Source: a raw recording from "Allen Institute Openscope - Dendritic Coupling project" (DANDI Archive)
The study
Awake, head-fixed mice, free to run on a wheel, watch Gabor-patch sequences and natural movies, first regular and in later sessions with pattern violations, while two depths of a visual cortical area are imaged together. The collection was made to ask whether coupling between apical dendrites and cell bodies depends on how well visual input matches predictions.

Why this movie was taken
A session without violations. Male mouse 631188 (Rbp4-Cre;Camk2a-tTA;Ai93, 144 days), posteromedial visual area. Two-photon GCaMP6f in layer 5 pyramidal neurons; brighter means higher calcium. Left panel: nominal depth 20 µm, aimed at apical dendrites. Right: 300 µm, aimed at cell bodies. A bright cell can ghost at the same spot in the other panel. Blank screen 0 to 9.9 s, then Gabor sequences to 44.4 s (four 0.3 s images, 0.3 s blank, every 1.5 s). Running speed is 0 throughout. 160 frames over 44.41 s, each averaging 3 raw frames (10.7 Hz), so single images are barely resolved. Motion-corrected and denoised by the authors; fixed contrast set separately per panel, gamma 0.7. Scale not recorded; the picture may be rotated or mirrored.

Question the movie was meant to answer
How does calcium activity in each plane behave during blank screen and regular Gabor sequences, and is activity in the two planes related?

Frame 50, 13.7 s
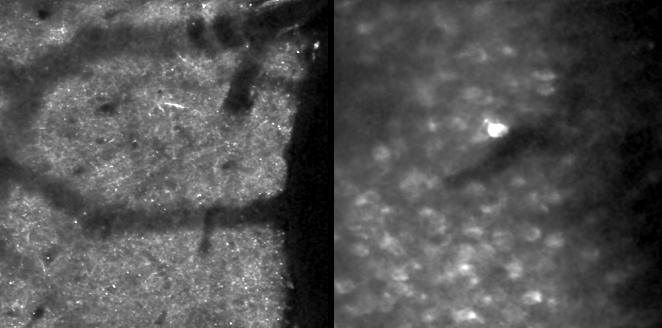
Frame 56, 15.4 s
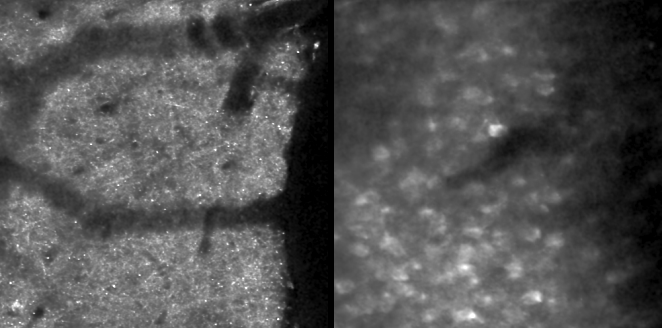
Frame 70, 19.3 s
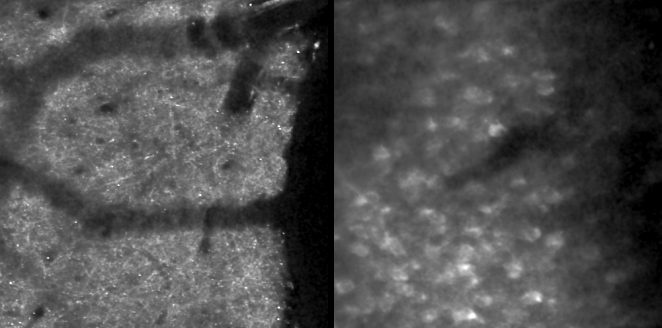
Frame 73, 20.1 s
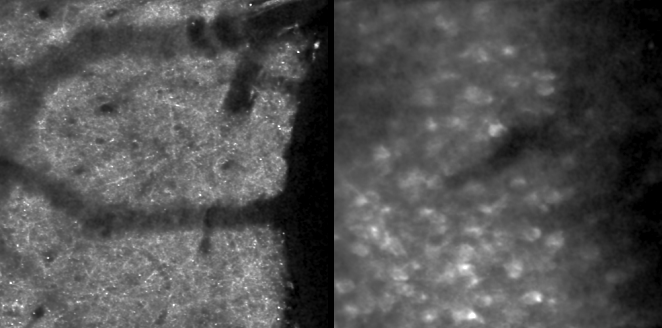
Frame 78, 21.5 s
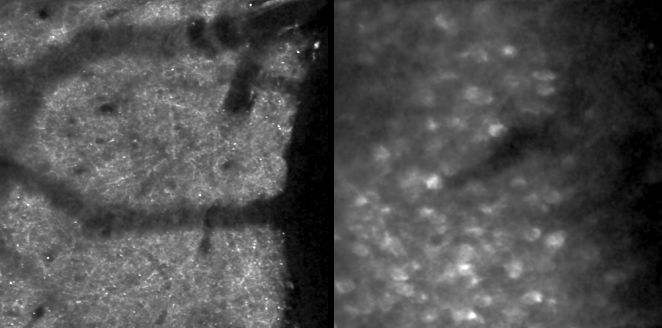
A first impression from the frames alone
The elongated tuft branch may become active before its candidate soma bursts. The same process seems faintly visible at 12.6 s, before the 13.7 s burst, and at 34.1 and 35.5 s, before the bursts at 35.8 and 36.6 s. At 34.1 s the soma is still near its lasting baseline; at 35.5 s it has only edged up. After each burst the branch clears first. Pure back-propagation predicts a branch signal no earlier than the soma's. A faint precursor instead suggests subthreshold tuft drive or a local dendritic event that later recruits somatic bursting. The notes left the order unresolved by looking only at the peaks. Alternatives: a few somatic spikes hidden by the soma's bright baseline, slow axial drift bringing the branch into focus, or a branch belonging to another cell. Faintness and soma: seen in frames; shared identity and direction: inference.

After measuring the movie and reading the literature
Denoising probably fakes early dendrite glow
The faint glow of a dendrite in the seconds before its nerve cell bursts is most probably made by the noise-removal software, because a similar step, at a fixed count of about 30 camera frames, precedes 508 of 581 sudden flashes in six recordings from four mice.

First, what is missing. The undenoised recording was not available, so that the denoiser causes the early glow is an inference. One measurement also runs against the simplest version: the candidate soma shows no matching early step in any of three bursts, though 30 of 187 deep-plane events likewise lack one.

The claim is that a thin tuft branch brightens seconds before the layer 5 cell body it may belong to, so that tuft input might drive the burst. It rests on two episodes of one branch.

The branch is never dark, standing 54-98 units above its surround outside bursts. At 34.1 s it is close to that resting level (+3.4 units; 25% of control positions match it). The other two moments are present in the file: a flat shelf at about 11.2-13.1 s, before the 13.7 s burst, and a ramp at 35.2-35.5 s, before the 35.8 s burst. In both episodes the main rises of branch and soma share one 0.28 s frame. The branch clears sooner.

The shelf begins 10 displayed frames, or 30 raw frames, before the burst, and a step down follows 10 frames after its last bright frame. Symmetrical edges are expected of a filter window rather than of a dendrite. I aligned isolated sharp transients across both panels of this movie and five others, from four mice. In 508 of 581 the signal steps up across frame -10; in 12 of 12 panels the largest early step is at -10 or -9. At random times the same pixels go up about half the time. After short events, 413 of 450 step down across +10. The step sits at -9.4 frames at both 10.7 and 9.5 Hz, so it follows frame count, not seconds. Simulated transients show that the event selection does not create it. The branch's shelf is ordinary among 38 tuft events of its panel.

The shelf is therefore very probably leakage of future frames. The last ramp is less certain: ordinary by simple ROI, unusually large by pattern fit. Added leakage from the larger burst a second later, a few somatic spikes, or true local activity could contribute, and I cannot separate them. That branch and soma are one cell is also unproven; a neighbour flashing alone at 4.2 s leaves the branch unmoved, a single event.

Bias in denoisers that predict a frame from its neighbours is known (PMC10555843). What I did not find in print is this 30-frame step, in these six movies only. Averaging three frames cannot make it. In these movies, pre-event activity and fine onset order within about 3 s of a transient should be checked against undenoised data.

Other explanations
Tuft-first drive or a local dendritic event (about 6%, mainly for the 35.2-35.5 s ramp). For: larger fractional rise than the soma, unusual by pattern fit, no equal step in the soma. Against: the shelf's edges at 30 raw frames before and after, the same step in 351 of 394 tuft and 157 of 187 deep events, and main rises in one frame.
Hidden somatic spikes (about 20% for part of 12.3-13.4 s and 35.5 s). The soma drifts from 128 to 183 units before 13.7 s; not separable from leakage here.
Resting brightness misread as precursor: best account of 34.1 s, with the leak as a possible small addition.
Lateral drift: not supported (at most 0.15 px). Axial drift: not measurable, unlikely to have edges at +/-30 frames.
Branch of another cell: open. It tracks the soma region best (pixel r 0.92 at the soma edge) and the wedge-shaped neighbour less (0.61 against 0.89); in the one event where the wedge flashes alone (4.2 s) the branch stays at 66-67 units. But wedge and soma brighten together at 35.8-36.0 s.
Crosstalk of the soma: its ghost is at the soma position (33 against 361 units), about 25 px from the branch.

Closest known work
PMC10555843 (SUPPORT; opened, passages), the nearest: DeepInterpolation and DeepCAD-RT predict a frame from past and future frames, and give high bias when imaging is not fast relative to the signal. Same: class of cause. Differs: voltage imaging; no window-edge step before events in the passages read. Left as new: only the measured step at about 30 raw frames in these six movies, a technical point.
PMC8833814 (DeepInterpolation; not openable): probable denoiser, an inference.
PMC11519979 (opened, passages) and PMC12552699 (opened, passages): spatial-temporal trade-off and over-smoothing in such denoisers; no pre-event step in the passages read.
PMC6974354 (opened, passages): V1 layer 5 soma and tuft transients strongly coupled, fewer toward the tuft; traced neurons; warns of artefactual local signals. No tuft-first lead in the passages read.
PMC10860604 (opened, passages) and PMC10192216 (opened, no match): earlier OpenScope data, compartments not paired within neurons.

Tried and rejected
Corrections to my first draft: it said five mice (there are four: 631188 three times, 621603, 662470, 647715) and 706 loosely selected events (the printed counts in a check sum to 686). The soma's missing step and the pattern-fit ramp were not reported there.
Same-shape control ROIs first made the 11-13 s shelf look biological; rejected after its edges fell at 30 raw frames and the step appeared in all panels. The first alignment's baseline ended near the step, so it was repeated with an earlier baseline, a random-time null and a simulation.
Processing of the excerpt: averaging 3 raw frames, resizing and gamma cannot spread light over 10 displayed frames; averaging does hide order within 0.28 s. Single-panel event sampling is clustered in time.
Could not be run: undenoised data, full session, axial drift, onsets finer than 0.28 s, branch tracing.

